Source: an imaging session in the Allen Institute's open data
# One familiar picture raises VIP cell activity across four visual areas

Familiar pictures are known to hold down the VIP interneurons of mouse visual cortex. In this mouse, one picture out of eight was an exception. When it began to repeat, VIP cells in primary visual cortex climbed over several seconds to a high level and stayed raised until another picture took its place. VIP cells in three higher visual areas favoured the same picture. The mouse could be sitting still throughout, with an ordinary pupil and no sign that anything had happened.

The session held a second surprise. The VIP response to a missing picture, often read as a signal of expectation, roughly doubled over the hour in three of the four areas. It stayed large even though the mouse stopped doing its task halfway through.

## The cells and the experiment

VIP cells, named for the vasoactive intestinal peptide they make, are inhibitory neurons that mainly inhibit other inhibitory neurons. Their chief targets are somatostatin cells, which inhibit pyramidal cells and also inhibit the VIP cells in return. Active VIP cells therefore tend to release pyramidal cells from inhibition. They receive cholinergic, noradrenergic and long-range cortical input, and they follow running and arousal. With familiar pictures they fall silent at each flash and ramp up in the gaps (Garrett and colleagues, 2020, eLife). All this comes from other work; only VIP cells were recorded here.

The Allen Institute imaged 124 VIP cells at once with the calcium indicator GCaMP6f, about 11 times a second, in a six-month-old female mouse. There were 28 in primary visual cortex (V1), 27 in the lateromedial area (LM), 31 in the anterolateral area (AL) and 38 in the anteromedial area (AM). Each area was sampled at two depths, all between 132 and 275 micrometres. Activity is given as ΔF/F, the percentage by which a cell's fluorescence exceeds its quiet baseline. Inferred firing means the bursts estimated from sharp rises in that signal.

A natural picture flashed for a quarter of a second every 0.75 seconds, with grey in between. It repeated for a series of typically 13 flashes and then changed, and a lick at the change earned water. Occasionally a flash was omitted. The mouse knew the eight pictures, here called A to H, from 27 earlier sessions. Five minutes of grey screen came before and after the hour-long task, and a short repeated film ended the session.

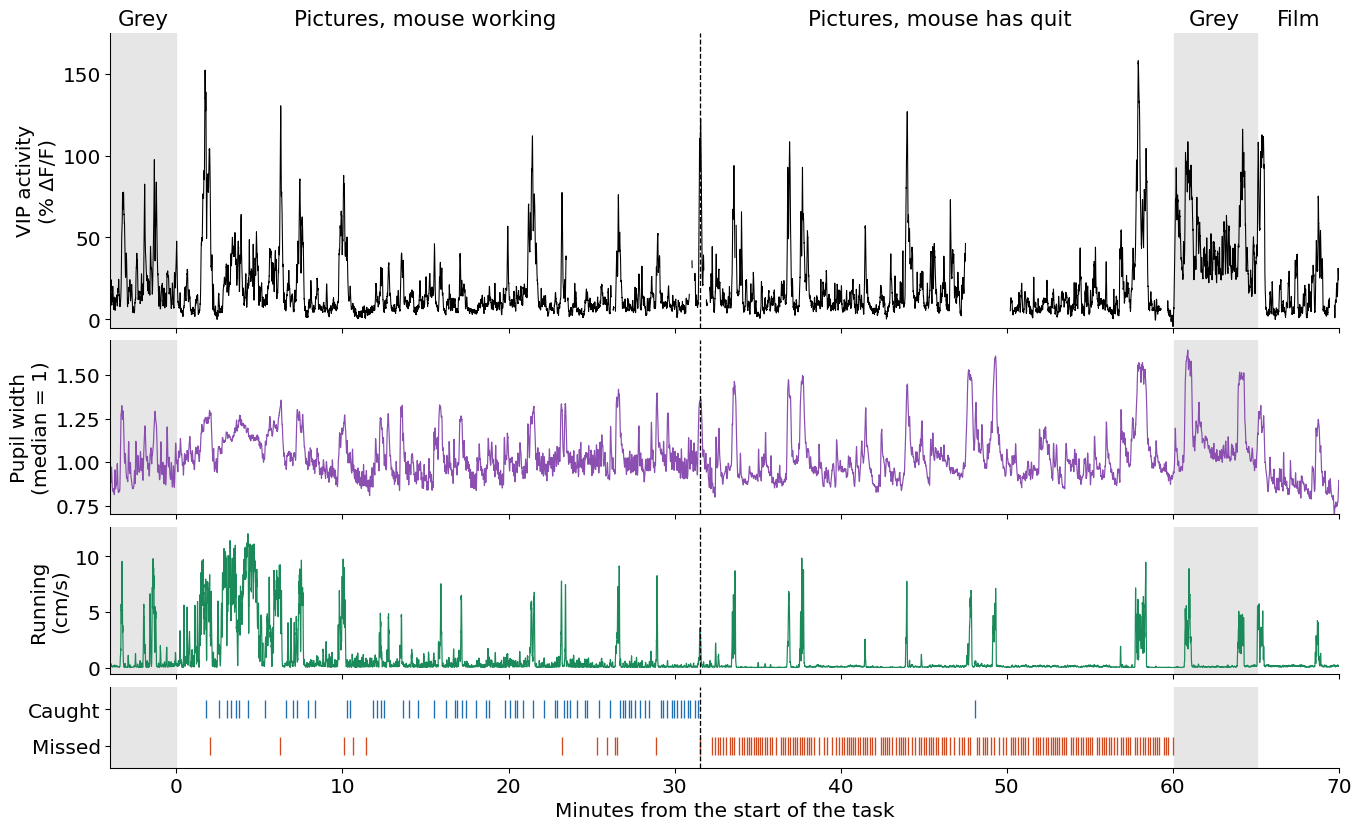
*Mean activity of all VIP cells, with pupil width, running and the outcome of each picture change. Gaps are stretches lost to imaging noise.*

For 31 minutes the mouse worked eagerly. It caught 69 of 81 changes, though it also licked on 5 of 12 sham changes and licked too early on three trials in four. Then it quit, and caught only 1 of the remaining 167. The same cells thus saw the same pictures with and without the animal's participation, although early licks postponed changes and made the series about twice as long during work.

## Most cells favour the same picture

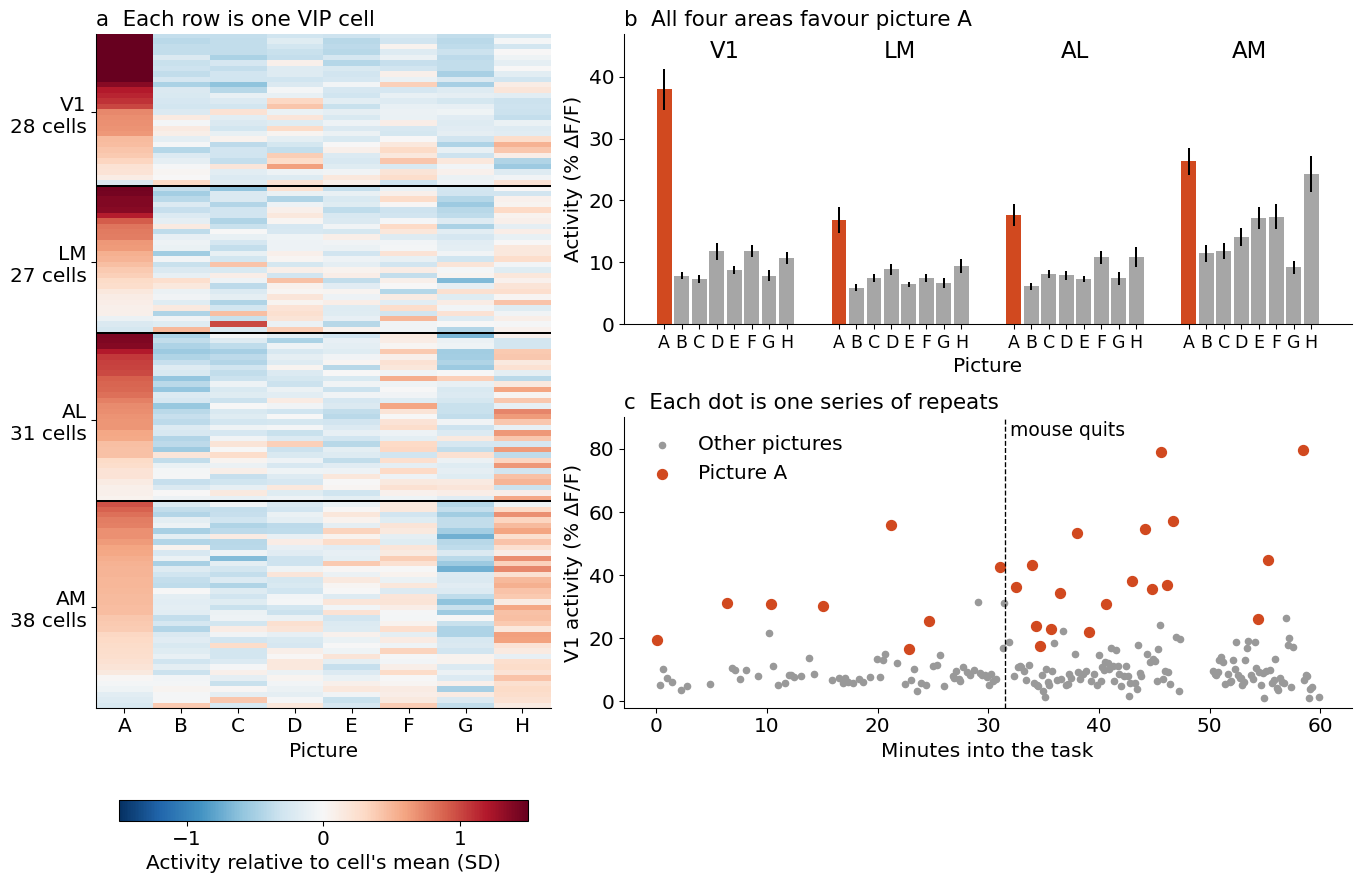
*Sustained activity from the fifth flash of a series onward, with the mouse still. Error bars are standard errors across series.*

The sustained activity of 96 of the 124 cells depended on which picture was repeating. These cells did not divide the pictures among themselves. Seventy were most active during A and 16 during H, leaving ten cells for the other six pictures. Inferred firing, which misses weak or steady activity, showed a preference in only 28 cells, but 23 of those also favoured A.

V1 cells averaged 38% ΔF/F during A and 9.5% during the other pictures, and their inferred firing was about six times higher. Five cells supplied more than half of that gain, while the typical V1 cell rose by about 11 percentage points. The same contrast was 17% against 7.5% in LM, 18% against 8% in AL, and 26% against 15% in AM. AM alone had a clear second favourite, reaching 24% during H. In V1 the effect was so dependable that a series of A outdid a series of another picture in about 99 of 100 pairings.

Arousal does not explain this. Pupil width during A was within 1% of its width during other pictures, and gaze, licking and residual movement did not differ by picture. Stray light does not explain it either, since V1 cell bodies brightened about twenty times more than the tissue around them. Cells that fluctuate together can agree by chance, but the agreement here exceeded that in more than 99% of shuffles of the picture labels.

V1 showed the preference both while the mouse worked (32% against 9%) and after it quit (41% against 10%). In the higher areas it was much weaker during work, when only eight usable series of A occurred. A preference shared so widely suggests that VIP cells pool their input broadly and follow some coarse property of the scene.

## The favoured picture excites some cells and lifts others between flashes

With the other seven pictures, inferred firing in V1 collapsed after each flash, to 12% of its level at flash onset. With A it averaged 85%, but that figure blends two opposite responses. Among the 17 cells at a depth of 175 micrometres, a flash of A raised firing to about one and a half times its onset level, peaking a quarter of a second after the flash began. Six of these cells were reliably excited, one far more than the rest.

Among the 11 cells at 275 micrometres, A still cut firing to 22%, against 7% for the other pictures. In LM and AL it cut firing to a little over a third. These cells gained mainly in the grey gaps, firing about three times as much between flashes of A as between other flashes. The shared preference thus arises in at least two ways, although one field at each depth cannot establish a difference between layers.

Removing the pictures altogether also raised the cells. When the task gave way to plain grey, 116 of the 124 became more active. With the mouse still and its pupil matched in size, the population rose from 10% to 39% ΔF/F, and it stayed raised for the whole five minutes. The same grey before the task gave only about 20%, so the level depends on more than the screen. The cells that gained most from grey tended to be those that gained most from A (rank correlation 0.49). V1 activity during A lay between its levels on the grey screen before the task (24%) and after it (52%).

The film also moved the cells as a group. Of 79 cells that responded consistently over six viewings with the mouse still, 67 peaked within the same 11 seconds of the 30-second clip. AM cells typically peaked at 19 seconds and V1 cells at 25, so the areas were following the scene somewhat separately.

Other work shows that VIP cells in V1 respond to faint gratings and are suppressed by strong ones, with somatostatin cells tuned the opposite way (Millman and colleagues, 2020, eLife). A reasonable guess is that A has little contrast in the part of the visual field these cells serve. It would then drive some VIP cells and leave less lasting inhibition on the rest. The pictures themselves were not available to check this.

## Activity builds slowly and falls quickly

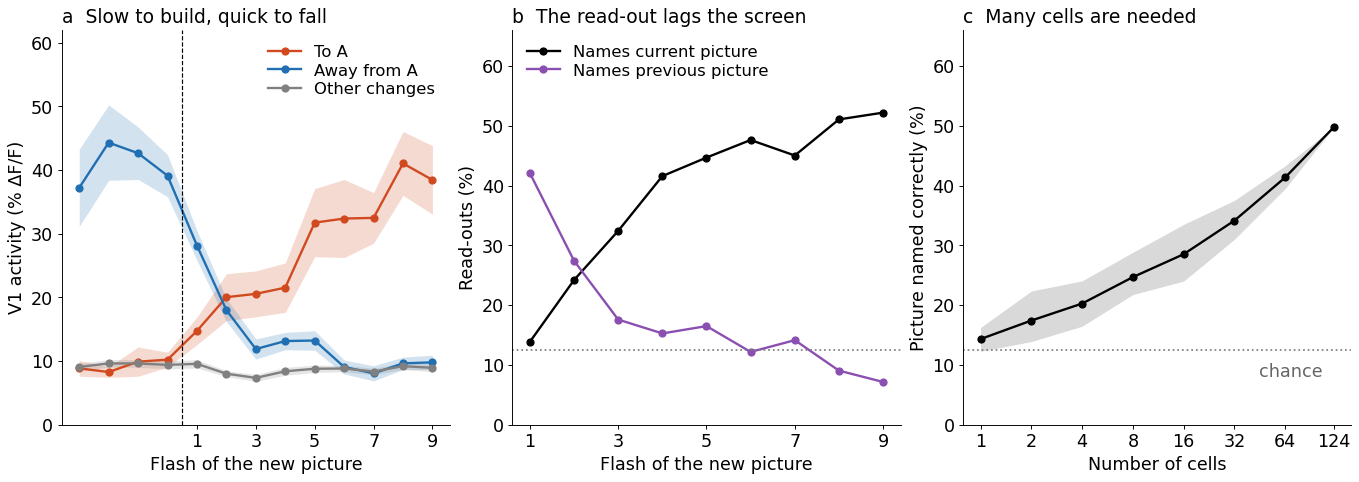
*(a) V1 activity around picture changes, with standard errors. (b) Which picture the population indicates on each flash after a change. (c) Accuracy for random sets of cells. Dotted lines mark chance.*

The upper V1 cells answered the very first flash of A, with a brief step of about 11 percentage points, but the sustained level took several flashes to develop. Over 19 changes to A with the mouse still, V1 as a whole went from 10% ΔF/F to only 15% on the first flash, and averaged 35% on the fifth to ninth. Later flashes beat the first in 17 of the 19 cases. The rise took 1.8 seconds to reach halfway (95% interval 0.9 to 3.5). When another picture replaced A, the fall in V1 reached halfway in 0.44 seconds (0.3 to 0.8). LM, AL and AM rose about as slowly, with half-times of roughly two seconds.

Calcium accumulates, and the indicator can exaggerate a slow rise. But inferred firing also grew with repetition, the first flash giving only about a third of the eventual increase. Most of these changes came after the mouse had quit, so the time course mainly describes passive viewing.

Activity during a flash cycle therefore depends on the flashes before it, and here repetition raises it. Heintz and colleagues (2022, Nature Communications) found that VIP cells grow more responsive over seconds of steady high-contrast stimulation, while most somatostatin cells grow less so. Two populations that inhibit each other could produce the asymmetry seen here. VIP cells would gain ground gradually as their rivals weakened, and one effective flash would hand control back. That mechanism remains a guess.

## The population reports the recent scene

From one flash cycle well into a series, the 124 cells identified which of the eight pictures was showing 50% of the time, on series the read-out had never seen. Chance is 12.5%, and pupil, gaze, running and licking together managed 14%. Eight cells gave 25% and 32 cells gave 34%, with no ceiling in sight. Telling A from the rest was far easier: four V1 cells were right 82% of the time, against a chance level of 50%. The cells also carried finer differences, separating the other seven pictures with 45% accuracy. The eight-way read-out was the same during work and after quitting (49% and 51%).

This calcium signal ran behind the screen. On the first flash of a new picture, the population indicated the previous picture 42% of the time and the current one only 14%. The current picture took the lead on the third flash, 1.5 seconds after the change, long after the working mouse's typical lick at 0.4 seconds. The first flash did leave a mark, however. With the carry-over discounted, it identified the new picture among the remaining seven 27% of the time, about twice chance.

The lingering trace of the old picture need not be a memory held in spikes. Inferred firing gave a much poorer read-out (22%) and showed no bias toward the previous picture, so slowly clearing calcium probably accounts for much of it. The same caution applies to omitted flashes, during which the population still identified the current picture about 40% of the time. Najafi and colleagues (2025, iScience) describe VIP omission responses as carrying no picture identity. The two results can coexist: here the size of the population's omission response did not depend detectably on the picture, but the level from which it started did.

## The omission ramp grows with time and outlasts the mouse's effort

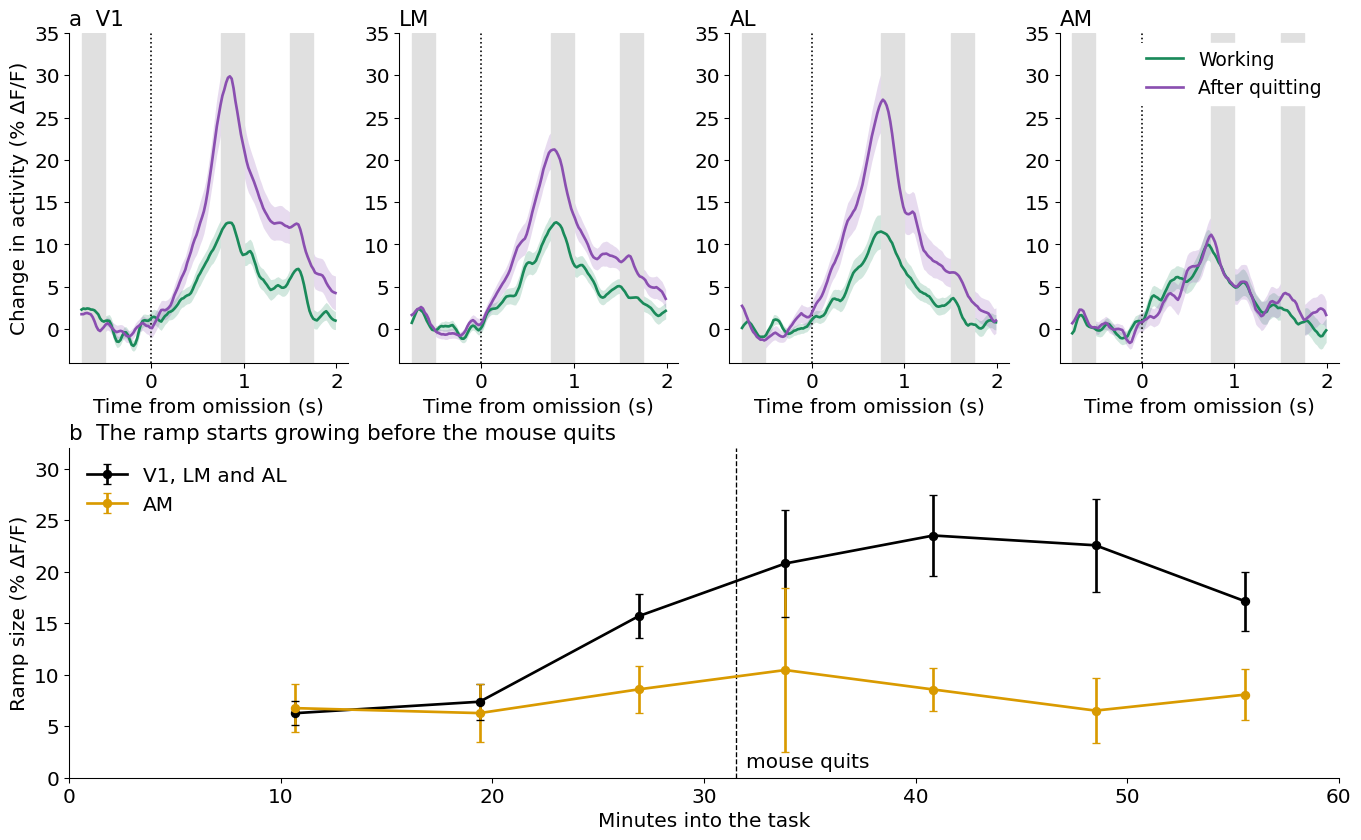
*Responses to an omitted flash with the mouse still, with standard errors. Grey bands are flashes and the dotted line marks the missing one.*

When a flash was omitted, 90 of the 124 cells ramped up and none was reliably suppressed. Responders made up 71 of 86 cells in V1, LM and AL, but only 19 of 38 in AM. Every area peaked at about 0.8 seconds, as the next picture arrived. The higher areas reached half height at 0.43 to 0.44 seconds and V1 at 0.52, a gap too uncertain to establish an order. Individual cells kept their order only weakly from one half of the trials to the other (rank correlation 0.23). They behaved more like one shared ramp than a sequence. Sixteen cells detected a single omission with 77% accuracy, and all 124 reached only 83%.

The ramp was larger once the mouse had quit. Comparing 64 omissions during work with 73 afterwards, all with the mouse still, it grew from 10% to 23% ΔF/F in V1, from 10% to 18% in LM and from 10% to 22% in AL. It grew in 74 of the 86 cells in those areas. In AM it stayed at about 8%. Dim cells inflate these ratios somewhat; measured against each cell's own noise, the growth was 1.6- to 1.9-fold.

Pupil width was nearly identical in the two sets of trials, resting fluorescence changed by less than a tenth, and the growth survived allowance for which picture was showing. Licking accounted for only a small part. Omissions during work with no lick nearby gave 12% across the three areas, against 21% after quitting.

The growth was not a switch thrown at the moment of quitting. It began in the last ten minutes or so of work, while the mouse still caught most changes, and then levelled off. One session cannot separate fading motivation from satiety or from simple prolonged exposure. What it does show is that the ramp needs no active pursuit of reward. That fits a rebound from visual suppression, in line with electrical recordings in which visual cortical neurons ramp straight through the time of the missing picture (Nitzan and Buzsáki, 2025, Science Advances).

AM was capable of a larger ramp under other conditions. During movement in the working period, mostly early in the session, its ramp roughly tripled. So did AL's, while those of V1 and LM hardly changed. Different states may thus enlarge the ramp in different areas, although this rests on only 26 omissions during movement.

## Arousal lifts nearly every cell and preserves the picture effect

The largest signals of the session came from the animal's own state. Nineteen times during the task the pupil widened by more than a quarter, typically for 13 seconds and nearly always with a bout of running. VIP activity then averaged 64% ΔF/F, against 12% at rest. These episodes filled 7% of the usable task time but held 41% of all inferred firing. Across the hour, 112 cells rose with the pupil and four fell.

Over the whole task, the cells followed the pupil more closely than the legs. Pupil width predicted 55% of the variance in population activity in held-out stretches, and movement of the brain 11%. Running speed predicted 17%, or about a third when its course over the surrounding seconds was counted, and added almost nothing to the pupil. The pupil's advantage arose during work; after the mouse quit, the two predicted about equally well.

A long early run at 7.5 centimetres per second, with a moderately wide pupil, raised the cells only to 28% ΔF/F. Slower late bouts at 4.8 centimetres per second, with a much wider pupil, raised them to 75%. Cholinergic or noradrenergic input common to all four areas is the likely source, though neither was measured.

Arousal did not wash out the picture preference. With a small or ordinary pupil, V1 cells sat at 33% during A and 9% during other pictures. With the pupil 15 to 30% wider than usual, they sat at 104% and 34%. Arousal may therefore amplify whatever activity the scene permits. But only seven series of A fell in the aroused range, and those after the mouse had quit averaged nearer 70%.

These episodes did not help the mouse. While working, it caught 6 of 13 changes that came when its pupil was more than a fifth wider than usual, and 63 of the other 68. It caught only 7 of the 13 changes that came when VIP activity was highest. The session cannot tell whether the cells contribute to such lapses or merely accompany them.

## Reward does little

In mice learning an auditory task, reward activates most VIP cells across the cortex (Szadai and colleagues, 2022, eLife). Little of that appeared in this well-trained animal. Over 46 rewarded changes that did not involve A, the pupil widened by about a tenth, yet mean activity moved by only 0.6 percentage points, no more than its standard error. Inferred firing rose by at most a tenth as much as during an omission. Unrewarded changes after quitting lowered activity by about 2 points, so reward may offset a small dip.

Drinking also moved the brain and shifted brightness in opposite directions at the two depths, which could hide small responses. A plausible reading is that water expected after weeks of training no longer recruits these cells strongly.

## What this suggests about the circuit

In this one mouse, VIP activity reflected the scene of the last few seconds, the time since the last flash and the level of arousal. The picture change and the reward, the two events that define the task, mattered much less.

If these cells inhibit somatostatin cells as they do elsewhere, then the inhibition reaching pyramidal cells may be reset for each scene, slowly and across several areas at once. Such a circuit could raise cortical sensitivity when input has been weak for a while and withdraw the boost as soon as strong input returns. Testing that would take pictures of controlled contrast and a simultaneous record of the somatostatin cells. Even without that test, the session shows that an average over familiar pictures can hide a large and orderly difference among them.

